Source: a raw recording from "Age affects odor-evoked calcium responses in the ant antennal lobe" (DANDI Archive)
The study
The authors image the antennal lobe of living clonal raider ants (Ooceraea biroi) during odour stimulation, to ask whether odour coding differs between young, nurse-like ants (about two weeks old) and older, forager-like ants (about two months old). Five general odorants, two alarm pheromones and the paraffin oil solvent were given; odours were at 3% or 48%.

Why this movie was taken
It is one of many recordings in that collection, not chosen for what it shows. An 18-day-old worker received 48% 3-hexanone, a general odorant, triggered from 2.4 to 7.4 s. GCaMP6s reports calcium in Orco-positive olfactory sensory axons in the glomeruli. Right lobe; up is lateral, right is anterior, though the picture may be rotated or mirrored. Top row: mean of 4 planes 25-70 µm deep; bottom: 4 planes 85-130 µm deep. Left: fluorescence; right: change from the mean of the first 3 volumes (dark grey none, brighter a rise, black a fall). 40 volumes, 1.21 s apart, 0-47.18 s; 0.385 µm per pixel. Only 8 of 33 planes are used, so some glomeruli are missed. Planes are aligned in x and y only: depth shifts can cause flicker or bright and dark mottling, and bleaching can cause slow dimming.

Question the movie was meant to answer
Does calcium in the antennal lobe change around the 3-hexanone stimulus, and if so where and when?

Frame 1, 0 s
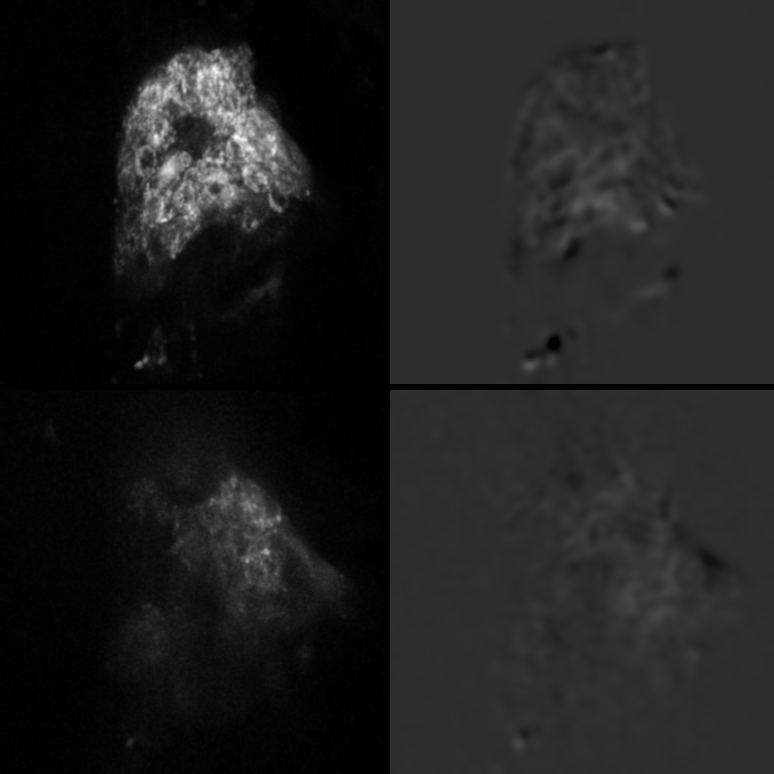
The right antennal lobe is at rest, before any odour. It is the first olfactory relay of this ant's brain: axons of olfactory sensory neurons arrive from the antenna and end in glomeruli, where they synapse onto projection neurons and local interneurons. In insects generally, neurons expressing the same odorant receptor converge on the same glomerulus, and Orco is the co-receptor those receptors need to form an odour-gated channel. Odour binding depolarises the neurons, spikes reach the terminals and calcium enters through voltage-gated channels, so GCaMP6s here reports sensory input, not the output of the lobe.

Resting indicator fluorescence outlines densely packed glomeruli in the superficial planes, some as rings, probably because axons terminate around their rims. Unlabelled gaps may hold Orco-negative neuropil, tracts or cell bodies. Deeper terminals look dimmer, probably from light scattering and sparser labelling.

No glomerulus is distinctly active: the change maps show weak mottling and paired rises and falls along edges, which suggests small tissue movement. This volume also belongs to its own baseline, so little change is expected. The 3-hexanone pulse, from 2.4 s, will test which glomeruli receive ketone-driven input, how strongly and for how long.

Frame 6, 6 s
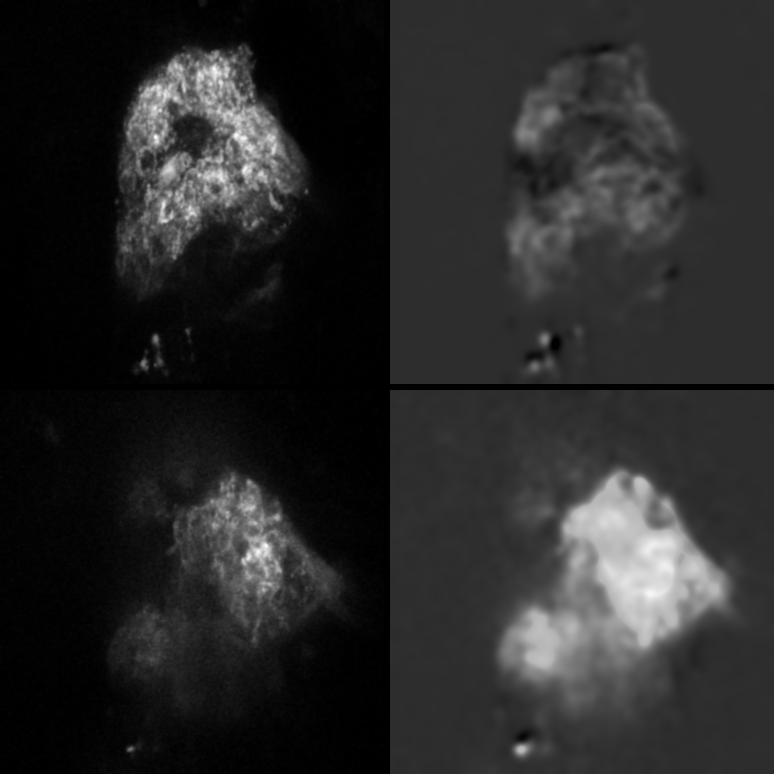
Deep Orco-positive axon terminals brighten strongly during the 3-hexanone pulse, consistent with odour-driven calcium entry. They show no clear rise at 2.4 or 3.6 s, then brighten unevenly by 4.8 s, to about 1.5 times rest, and to more than twice rest by 6 s, in the main deep cluster and a smaller separate one, nominally posterior and medial. Odour delivery probably accounts for much of this lag, with GCaMP6s kinetics and coarse sampling adding to it. The build-up fits sustained receptor drive and a slow indicator.

Superficial glomeruli gain only weak, patchy signal, so the strongest early input appears deep in the lobe.

Not all of the rise need be calcium: the superficial medial edge dims in the single volume at 3.6 s and recovers by 4.8 s, a brief tissue movement, and the deep outlines change slightly by 6 s. The superficial outlines otherwise hold, and the two deep clusters rise together, so calcium is the simpler reading. A broad response to so concentrated an odour is plausible: in honeybees, more glomeruli join as concentration rises (PMC3474990).

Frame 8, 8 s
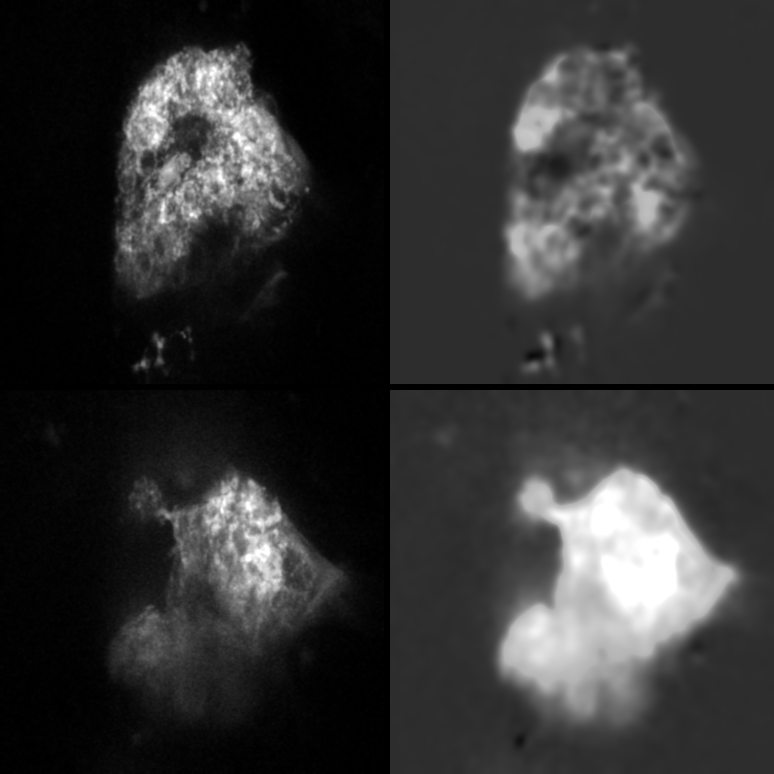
Calcium in the sensory terminals is still climbing about a second after the command ended at 7.4 s. This probably reflects odour clearing late from the line and antenna, plus GCaMP6s lag. Signal in the main deep cluster reaches about 3.5 times rest and spreads through dimmer neuropil to the posterior-medial cluster, so the two no longer look separate. Some of that bridge may be axon bundles carrying calcium, or scattered light from bright terminals.

The superficial lobe now joins in, unevenly but widely: a posterior-lateral glomerulus brightens by 7 s, and by 8 s a posterior-medial patch and an anterior patch have about doubled, with most of the labelled neuropil above rest. Their outlines barely change, so odour-driven input is the better explanation there, though its size remains uncertain.

A small deep knob, faint at rest, brightens almost beneath the posterior-lateral glomerulus, and a thin strand that could be its axon bundle turns crisp within two volumes. Calcium could raise both, but such sudden sharpness suggests that a little tissue has also shifted into the deep planes.

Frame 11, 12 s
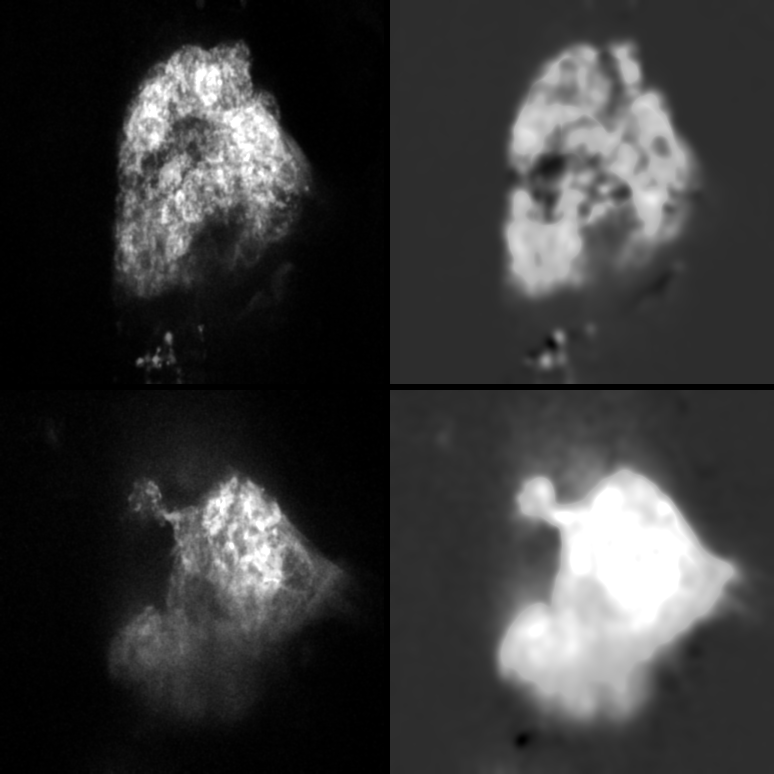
Calcium signal in the sensory terminals has not begun to decay, although the odour command ended almost 5 s ago. The main deep cluster still brightens, to about four times rest, but more slowly than during the pulse. The larger change is now superficial: from 10 s the rise covers most of the labelled neuropil, the posterior-medial patch fills in, and the posterior-lateral and anterior patches grow into broad bands. GCaMP6s lag alone should not sustain a climb this long. Concentrated 3-hexanone may linger in the line or antenna and keep receptors driven, or residual calcium may clear slowly from the terminals.

Tissue drift is now harder to dismiss. The central unlabelled gap more than doubles its signal from 10 s and partly fills, a lateral glomerulus stands out more sharply, and the superficial texture looks less and less like its resting pattern, so different tissue has probably entered the planes. A small posterior-central spot stays about a fifth below baseline beside rising neighbours; displacement could explain this, though reduced firing or presynaptic inhibition is possible.

An input rise with added depth drift fits best, but their shares cannot be separated yet.

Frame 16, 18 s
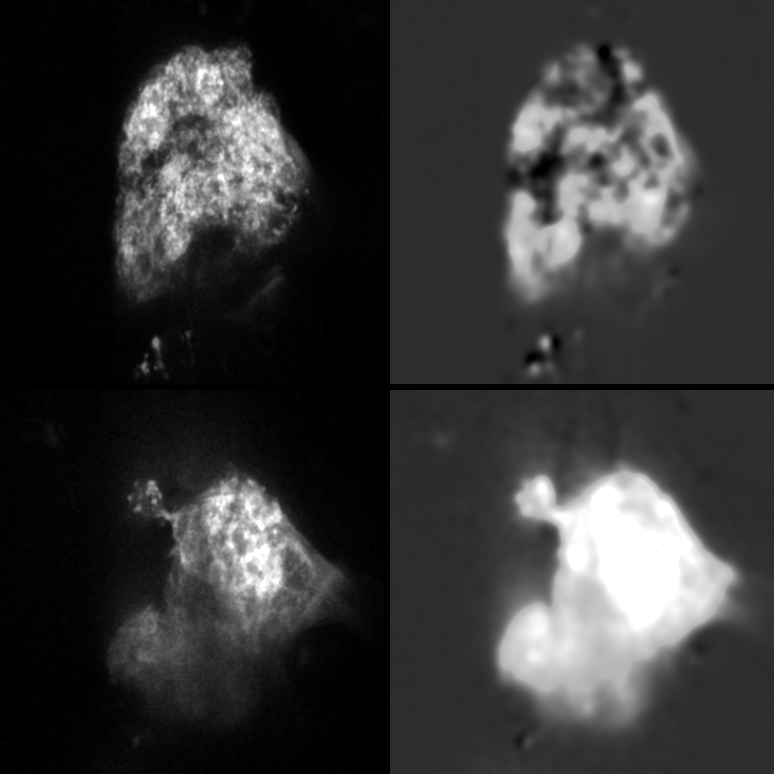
Calcium in the sensory terminals passes its peak. The main deep cluster is brightest at about 14.5 s, more than four times rest and 7 s after the odour command ended, and at 18 s still holds about 94% of that rise. Its lateral part, the posterior-medial cluster and the dimmer neuropil between them have lost roughly a tenth, while the medial core has lost almost nothing. GCaMP6s alone should have dimmed more by now, so persistent 3-hexanone or slow calcium clearance probably contributes.

Superficial terminals have turned down further: they peak between 12 and 16 s, and by 18 s the posterior-lateral and posterior-medial patches have lost about a fifth of their rise and the lateral tip about two thirds. The tip now lies near baseline, in places below it, and the posterior-central fall widens, while neuropil just beside the medial gap still gains signal. The gap's margin becomes a sharper arch, so some of this reshuffling is probably drift, although fading input or presynaptic inhibition could lower some glomeruli.

The deep knob and its strand hold their brightness while most terminals around them begin to fade, as a lasting shift in depth would predict.

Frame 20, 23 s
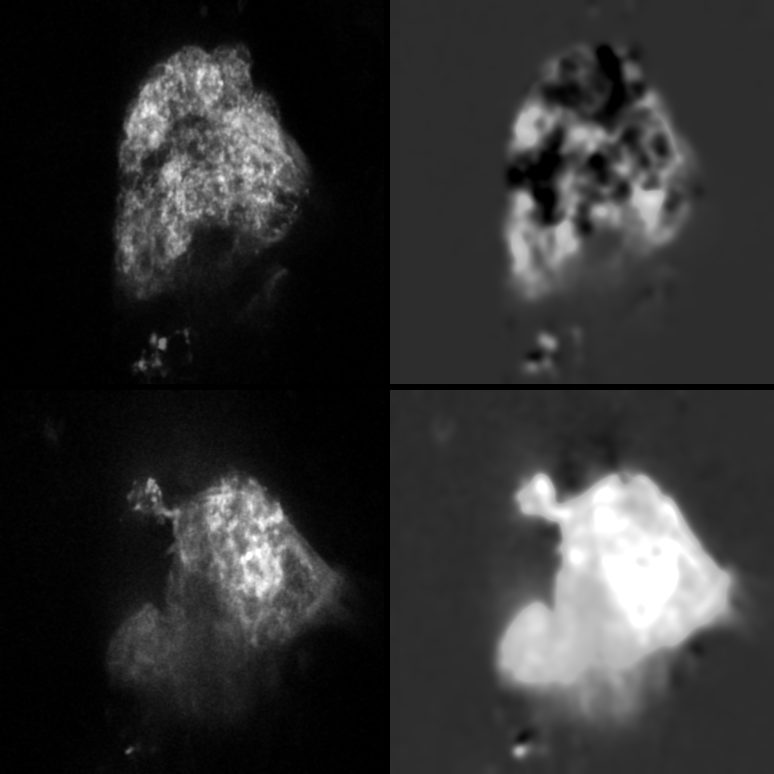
Calcium in the deep sensory terminals is now falling clearly, joining the superficial decline, about 11 to 16 s after the odour command ended. The strongest part of the deep response contracts toward the medial half of the main cluster, which still holds over 80% of its peak rise at 23 s. The lateral half and the posterior-medial cluster have each dropped to about two thirds. Because this decline is gradual while the outlines hold nearly still, fading receptor drive and calcium clearance probably explain more of it than new movement, although bleaching may add to it.

Superficial rises shrink around the medial gap, yet a posterior-lateral and an anterior-medial patch persist. That unevenness argues against uniform bleaching alone, and could reflect longer-lasting input to some glomeruli or retained displaced tissue. The posterior-central and lateral falls deepen, probably as fading calcium exposes an earlier displacement or bleaching; inhibition cannot be excluded.

The deep knob and strand do not dim, which strengthens the case that a lasting depth shift sustains their signal. Together these changes fit a slowly decaying odour response over a shifted baseline.

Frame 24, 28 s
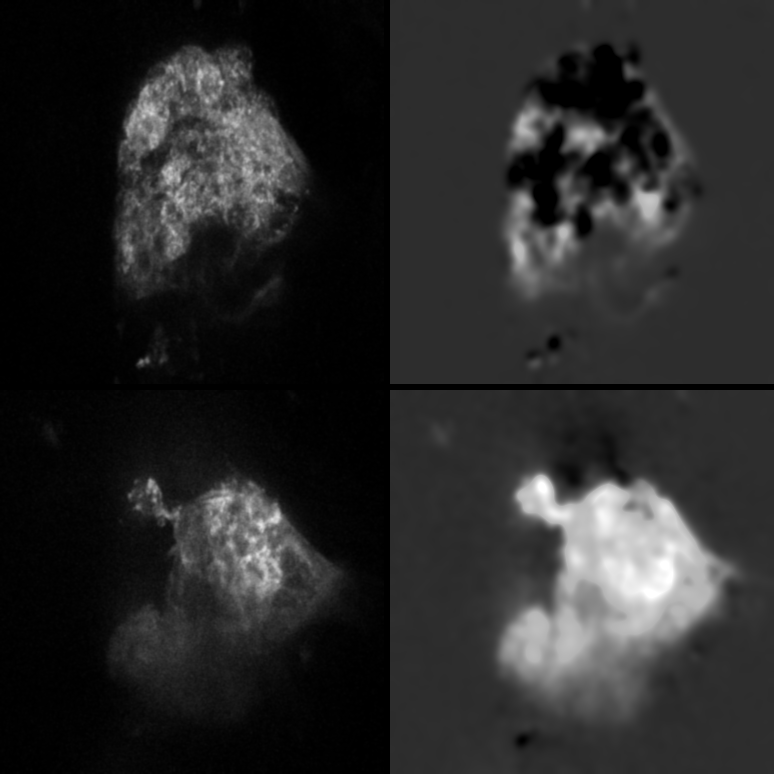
Calcium keeps draining from the deep sensory terminals, about 16 to 21 s after the odour command ended, and by 28 s the main cluster has lost more than half of its peak rise. The strongest signal retreats to a crescent on the medial side of the main cluster, then dims enough by 28 s to show uneven structure within it. The bridge to the posterior-medial cluster also thins, so the two begin to separate again. This roughly retraces the build-up, which favours fading 3-hexanone input and calcium clearance, and supports the bridge being partly weak terminals or scattered light. The decline is not smooth: similar drops at 24 and 28 s strike both clusters, the anterior tip and a deep speck medial to the lobe together, so small movements of the whole brain ride on the fall.

Superficial falls spread over the lateral tip and merge centrally, and the superficial lobe as a whole is back to its resting brightness, while the posterior and anterior-medial rises shrink but survive. With outlines nearly fixed, bleaching and fading calcium over a displaced baseline probably explain this better than inhibition. The deep knob barely dims while the main core halves, consistent with a retained depth shift.

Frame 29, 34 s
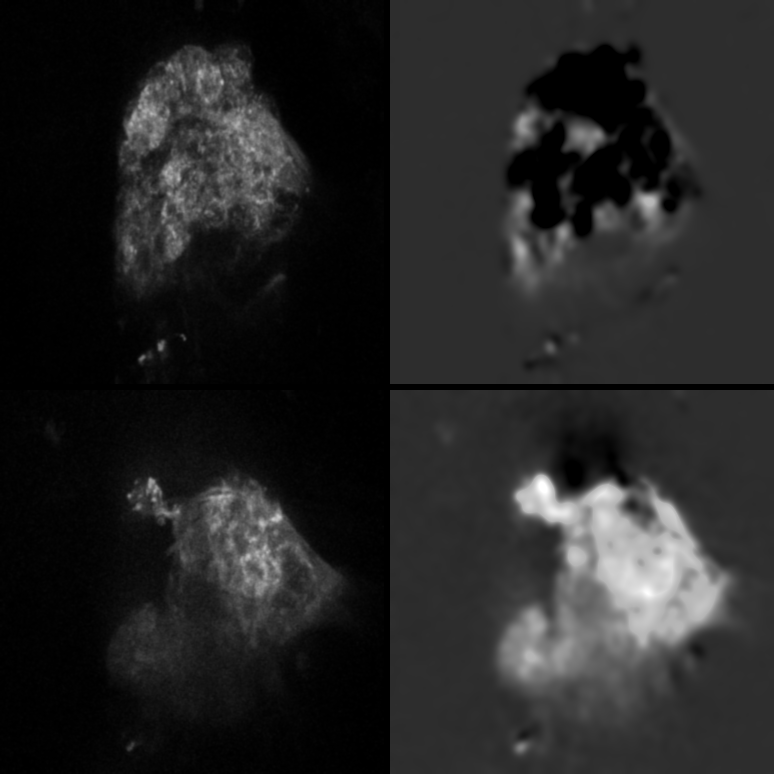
Calcium continues to drain from the deep sensory terminals, about 21 to 27 s after the odour command ended. The medial crescent in the main cluster shrinks to a thin rim, and its interior becomes pitted by 33 s. A small posterior compartment stands apart from 31 s, while the bridge and posterior-medial cluster fade further. Terminals probably clear calcium at different rates as 3-hexanone input wanes, uncovering glomerular structure that the peak had masked. The anterior flank dips at 33 s and partly recovers, so slight movement still contributes.

The knob barely dims and is now among the brightest structures in the deep change map, strengthening the depth-shift reading, although longer-lasting input to one glomerulus remains possible.

Superficial falls merge across the lateral tip and centre, and the surviving rises shrink. The deep fall just lateral to the main cluster darkens too, probably because less scattered light arrives from the dimming tip above it. Bleaching and fading calcium over displaced tissue still explain this more simply than inhibition.

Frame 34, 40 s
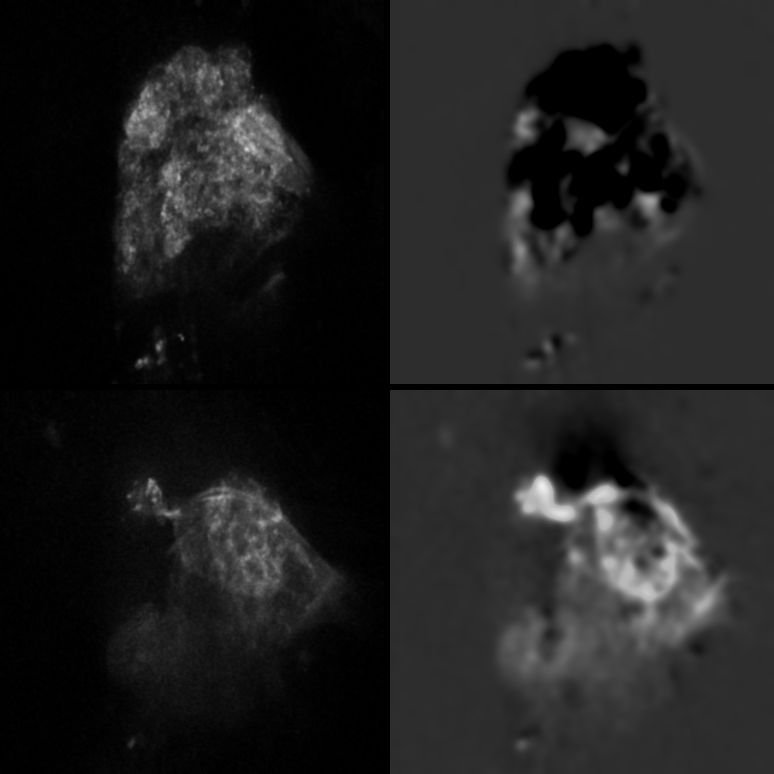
Calcium in the deep sensory terminals falls further toward its resting level, about 27 to 33 s after the odour command ended, leaving roughly a tenth of the peak rise in the main cluster by 40 s. Its change signal breaks into a ring with pits near baseline, lasting longest on the medial side, while the bridge and posterior-medial cluster fade to a weak rise. As the glare fades, a ring already traceable at 34 s in the medial core becomes clearer. It is probably a glomerulus whose terminals lie around its rim, so the remaining signal may be residual calcium there or a rim displaced since the baseline.

The decline is not smooth: the deep clusters drop at 35 to 36 s, partly recover at 38 s, then fall again. A superficial anterior-lateral patch sharpens at 36 s and again more strongly at 40 s, when the deep anterior tip also changes shape. This looks more like repeated tissue movement than renewed odour input.

The knob and strand begin to dim at last but still outlast the core, and the superficial lateral and central falls persist, as expected if a lasting depth shift and bleaching remain beneath the fading response.

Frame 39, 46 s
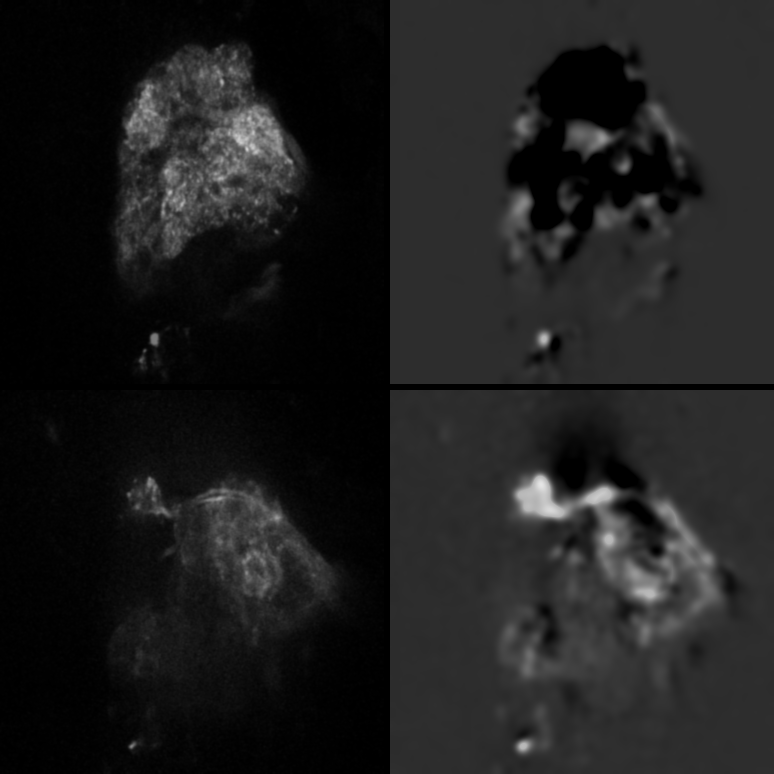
Calcium in the deep sensory terminals has largely drained, about 33 to 39 s after the odour command ended, and tissue movement now dominates what remains. The main cluster's ring fades and breaks up further, lasting longest on its medial side, while the posterior-medial cluster is barely above baseline. The anterior tip is strong at 40 to 41 s, weak at 42 s, strong at 44 s and weak at 45 s, and isolated specks medial to the lobe flicker partly in step. Input to receptor-specific glomeruli should not link these places, so the whole preparation is probably moving, perhaps through muscle contraction or haemolymph pumping.

A superficial anterior-lateral glomerulus slowly regains brightness until it outshines its neighbours, yet it stays at or just below its resting level; it has probably drifted back into the planes, although a late calcium rise cannot be excluded.

By 46 s the ring-shaped glomerulus seen since about 34 s is at its sharpest, more likely better focused than newly active. The knob, strand and superficial falls persist, so they are poor evidence of odour input. The gradual deep rise and fall remains the best candidate for a 3-hexanone response, though a solvent trial is needed to confirm it.

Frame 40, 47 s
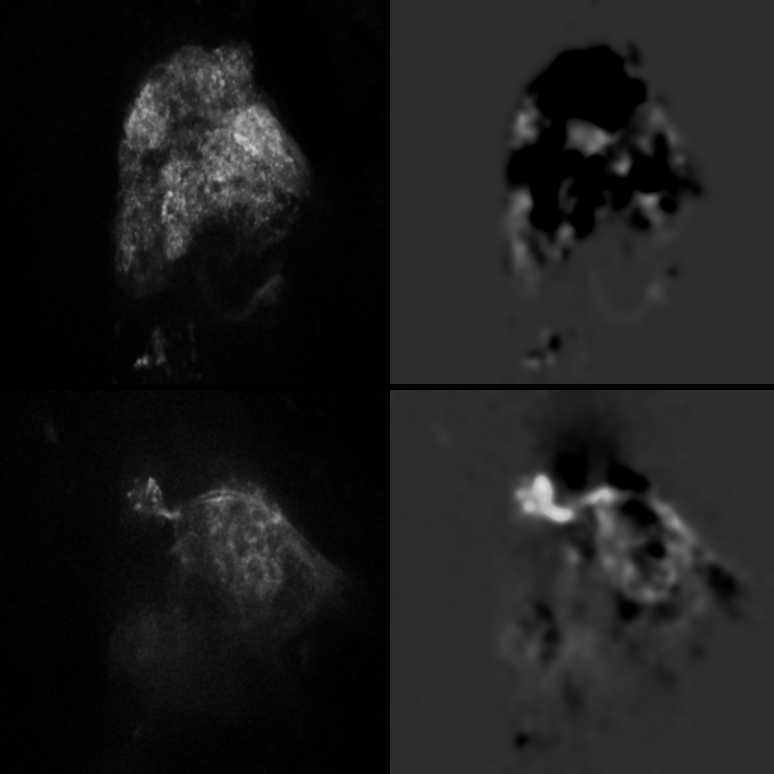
The tissue moves again in this last volume, about 40 s after the odour command ended, so the fresh changes say little about calcium. Within one volume the ring-shaped glomerulus that was sharp at 46 s blurs and dims without vanishing, the anterior tip darkens, the posterior-medial cluster loses its rim, and the deep speck medial to the lobe flips from above to below baseline as its superficial counterpart dims. Terminals in separate glomeruli would not change together like this, which supports the 46 s view that the ring had merely come into better focus.

The main deep cluster and the posterior-medial one now average almost exactly their pre-odour fluorescence, with small rises and falls cancelling, so their terminals have probably returned close to resting calcium, though bleaching could hide a small residue. The knob, strand and superficial falls persist, as lasting displacement plus bleaching would predict. Overall, deep terminals probably received 3-hexanone-driven input that began during the pulse, outlasted it and drained over tens of seconds; movement leaves its exact size and the superficial responses less certain.

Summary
In the antennal lobe, Orco-positive olfactory sensory axons from the antenna end in glomeruli. Odour-driven spikes admit calcium into their terminals, so GCaMP6s reports input to the lobe rather than its output. At 0 to 3.6 s the terminals showed no clear rise. Deep terminals brightened unevenly at 4.8 s and strongly by 6 s, during the 3-hexanone command, and peaked at about 14.5 s. The main deep cluster dominated, reaching over four times rest, joined by a dimmer posterior-medial one. The main cluster kept about 94% of its rise at 18 s, lost more than half by 28 s, lasted longest medially, and was back at pre-odour fluorescence by 47 s. Slow odour clearance, residual calcium and GCaMP6s kinetics may all have prolonged it.

Superficial glomeruli rose more weakly, spreading from about 6 s until most were brighter at 12 s. They declined from about 13 to 16 s, and much of the superficial lobe ended below baseline. Tissue also shifted, mainly from about 7 to 12 s: the deep knob, the filled gap and the superficial texture never returned to their starting appearance. The final state therefore combines a faded response with displacement and probably bleaching.

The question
Yes, with limits. Fluorescence changed around the stimulus, most convincingly in the deep main and posterior-medial clusters. They began rising at about 4.8 s, were near maximal from 12 to 18 s, and faded to baseline by 47 s. The contrast between 0, 12, 23 and 47 s shows this, and such a smooth, reversible course favours calcium. A second 3-hexanone trial in this ant, with less lasting drift, and trials in two other ants repeated the deep rise. In this ant's second trial the superficial rise was weaker, so drift probably inflates it here. The later falls and lasting knob are poor evidence of odour input. Isopropanol evoked a similarly broad deep rise in this ant, whereas 3% 4-methyl-3-heptanone in an older ant evoked no such rise. The response is therefore probably odour-driven but not shown to be specific to 3-hexanone, and without a solvent trial, air flow is not excluded. Glomerular identity stays unresolved.

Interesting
1. Deep terminals stayed active long after the command ended, with half the peak rise left about 20 s later. In Camponotus ants, projection-neuron calcium after 1 s odour pulses usually returned within several seconds (PMC2841603). Receptors may have been driven by lingering concentrated odour, or calcium may have cleared slowly. The persistence is fairly certain, its cause is not. Measuring odour at the antenna with a photoionisation detector, and comparing 3% with 48%, would help.

2. The deep response spanned two clusters and faded unevenly: at 23 s the medial core kept over 80% of its peak rise, the lateral part and the posterior-medial cluster about two thirds. Glomeruli may differ in receptor sensitivity or calcium clearance, and so carry information about odour timing. Confidence is low to moderate, because scatter and movement blur boundaries. Full-volume registration, single-glomerulus traces and repeated trials would test it.

3. Tissue shifted while the calcium signal was rising and stayed displaced. Similar lasting shifts accompanied isopropanol in this ant and 3-hexanone in two others, but not this ant's second 3-hexanone trial, which instead jumped abruptly and recovered. The ant may move in response to strong odour, or the brain may drift for other reasons. The shift is likely, but a behavioural link is speculative. Filming antennae and mouthparts during odour, solvent and no-stimulus trials, with a calcium-insensitive reference label, would separate motion from calcium.

